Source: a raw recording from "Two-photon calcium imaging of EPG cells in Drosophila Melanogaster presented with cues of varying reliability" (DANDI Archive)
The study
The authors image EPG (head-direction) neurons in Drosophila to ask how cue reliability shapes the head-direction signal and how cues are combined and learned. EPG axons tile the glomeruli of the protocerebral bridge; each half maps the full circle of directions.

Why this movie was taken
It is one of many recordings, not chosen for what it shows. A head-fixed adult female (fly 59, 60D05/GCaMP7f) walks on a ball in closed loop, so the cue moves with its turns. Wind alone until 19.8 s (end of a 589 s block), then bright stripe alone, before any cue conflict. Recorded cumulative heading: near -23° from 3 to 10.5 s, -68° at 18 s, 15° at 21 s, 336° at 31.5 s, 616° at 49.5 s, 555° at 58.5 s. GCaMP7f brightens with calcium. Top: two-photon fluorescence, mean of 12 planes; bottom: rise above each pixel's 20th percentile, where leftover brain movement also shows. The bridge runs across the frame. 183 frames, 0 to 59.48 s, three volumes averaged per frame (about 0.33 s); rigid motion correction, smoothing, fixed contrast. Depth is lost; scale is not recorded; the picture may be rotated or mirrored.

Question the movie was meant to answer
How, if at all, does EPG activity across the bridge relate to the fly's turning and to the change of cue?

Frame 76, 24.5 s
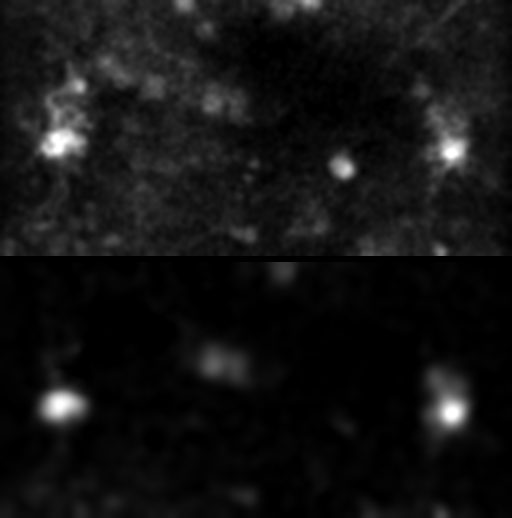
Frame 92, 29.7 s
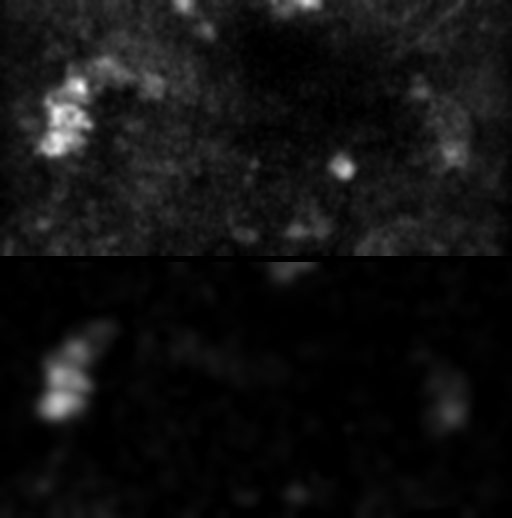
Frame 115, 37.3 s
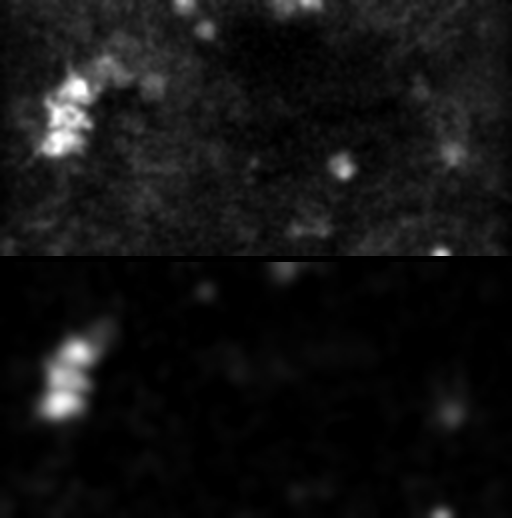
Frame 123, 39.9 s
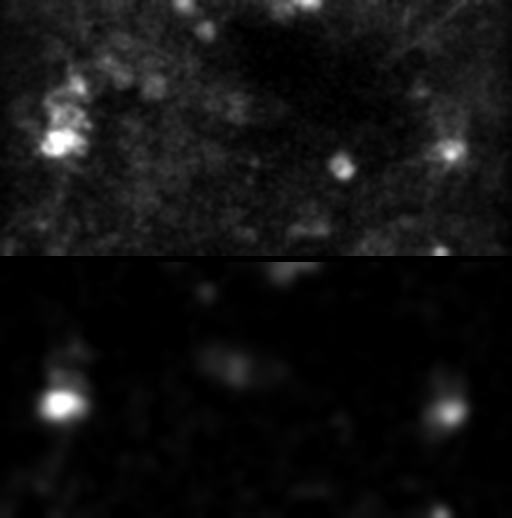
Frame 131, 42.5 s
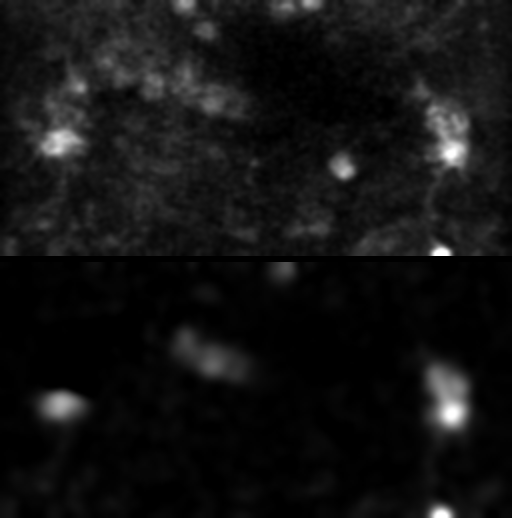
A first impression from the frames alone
The compass may have lost about one full turn and then re-locked to its old wind-era offset, instead of following with low gain. The notes compare bump travel with cumulative heading and conclude low gain and drift. Wrapped heading gives another reading. I counted glomeruli in the better-lit half from the lateral end (1) to the midline (8), by eye, and assumed 45° per glomerulus. The wind epoch then gives about 3.5 at -23° and nearly 5 at -68°; the bump is near 2.5 at 15° just after the switch. That map predicts about 2.5 at 390° (36 s), 1 at 462° (40.5 s), 6 at 594° (45 s), 5.5 at 616° (49.5 s), 6 at 598° (52.5 s) and 6 at 589° (54 s). The bump is at roughly 1.5-2, 1, 6, 5.5 (reached at 50.0 s), 6 and 6. From 36 to 54.3 s it advances about four glomeruli for 199° of turning, close to unity gain between these endpoints. Most of the missing turn arises between about 24 and 31.5 s, when heading rises from 157° to 336° while the bump goes back about one to one and a half glomeruli instead of on around the ring. An anchored ring attractor that has fallen more than half a turn behind could be pulled home by the shorter route, which would look like this backward drift. Note 19 counted only two to three glomeruli from 31.5 to 49.5 s, but at 49.5 s the bump was in mid-sweep; by 50.0 s it had advanced about four. If right, the stripe may carry the same offset as the wind had. My readings carry an error of half to one glomerulus, and some moments in this window (for example 48-49 and 51.0 s) miss the prediction by more.

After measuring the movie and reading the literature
Fly compass slips after cue switch, without re-locking
In one fly, after wind was replaced by a stripe, the compass signal stayed nearly still while the fly kept turning, so the mismatch grew through more than a full turn; it came back near its old value for a time but was far from it again when the clip ended.

Three limits come first. Heading is given only every 1.5 s, the rest of the stripe block is missing, and this is one event in one fly. A full-rate offset, the decisive test, could not be run.

EPG neurons hold a bump of activity in each half of the bridge; a steady difference between bump and heading means the compass is anchored. Under wind it was steady, within 12-15 degrees, though the fly hardly turned. The first reader proposed that after the change to a stripe the compass lost a turn, was pulled home by the shorter route, and locked again to the wind-era offset.

The loss is real. From 24.8 to 40 s heading rises 263 degrees and the bump moves -9 to -32, in seven of seven decoders.

The pull home is not supported. The bump began drifting back when it lagged by 49-101 degrees, when the shorter way was forward; later the fly turned 185-234 degrees past a bump that moved 6-57 (five decoders).

The lock is not supported, though some evidence favours it. From 36 to 54 s, 2 to 10 of 13 samples lie within 45 degrees of the wind offset, depending on decoder; three decoders are closer than most surrogate windows (p 0.006, 0.007, 0.027) and four are not. A simulated locked bump gave 13 of 13, but a simulated constant gain of 0.3 gave 7 of 13, so such a return needs no lock. At 55.5-58.5 s none of three samples is near, in any decoder. Constant low gain fails in turn, since it predicts forward motion during the standstill and a close match at the end.

Could the processing make this? Averaging 12 planes and three volumes blurs the bump, and the right half is dim towards the midline, so only four of its glomeruli were used; right-only and left decodes differ by 61 degrees at 22-29 s. This and uneven brightness can shift phase by tens of degrees. They do not make a locked bump stand still: with measured brightness the simulation recovered 269 degrees. Ending at 59.5 s could hide later settling.

Of five other flies, none shows a clear slip and re-lock; the later offset is near the earlier cue's in three and not in two.

The likely reading, untested, is that a newly shown stripe does not yet hold the compass. PMC12321575, the nearest paper opened, reports slow, variable anchoring, and bump shifts are known in darkness. What is left as new is the course of one slide.

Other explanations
1. One-turn slip then re-lock at the wind offset: about 12%. For: the path25, zL and normL results above. Against: 2-10 of 13 samples near, by decoder, where a simulated lock with sweeps gives 13 of 13; 0 of 3 afterwards.
2. Pulled home by the shorter route: about 5%. Against: in the five decoders the backward drift began at a lag of 49-101 deg, when the shorter way home was forward. Between the half-turn and full-turn crossings heading moved 185-234 deg and the bump 6-57 deg. For: 12-37 deg of further backward motion did follow the half-turn crossing in path25, normL, dffL and the fitted-bump models (by subtraction).
3. One constant low gain: about 13%. For: a simulated gain of 0.3 gives 7.2 of 13 samples near the wind offset and R 0.61, close to several decoders, so the apparent return needs no lock. Against: it predicts +84 deg at 24.8-40 s (seen -9 to -32) and 3 of 3 near at the end (seen 0 of 3).
4. Sweeps at 44-54 s are real turns missed by the heading samples: cannot be tested here. A simulated lock with such sweeps would still keep 13 of 13 near wind if the sweeps were not in the heading.
5. Imaging cause: see full report; cannot explain 263 deg, could explain decoder spread of tens of degrees.

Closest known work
Nearest: PMC12321575 (opened), the same recordings; it already gives unsettled offsets, slow anchoring and fly-to-fly differences. Left as new: only the time course of one slide of more than a turn in one fly. PMC5440168 (opened, passages): EPG bump in darkness with drift and 'larger, low frequency shifts'; same kind of mismatch, no cue switch. PMC10060160 (opened, passages): mouse head-direction cells drift, reset to a shifted cue and return to baseline after brief exposure; close to the re-lock idea, other animal, known cue. PMC12724720 (not opened, abstract opening only): how fly compass cells learn to anchor to new cues.

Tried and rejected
Seven decoders (dF/F, normalised, z-scored, three fitted-bump models, 25-point path): all show the standstill; they disagree on 36-54 s. Right-only decode: rejected as a check on absolute phase because only four lateral glomeruli are bright. Lags of -1 to +1.5 s: best path25 R 0.79, so calcium delay does not rescue a lock. Direction of the last move: at 54-57 s it is backward by 120-233 deg in six decoders but forward by 120 in the z-scored one, and frames 171-174 show activity spread along most of the left half, so I claim the end position and not the direction. Unwrapped turn counts in fast-turning flies: unreliable. Residual R 0.90 for gain 0.5 against 0.76 for unity: not a fair comparison. First script failed on an import.

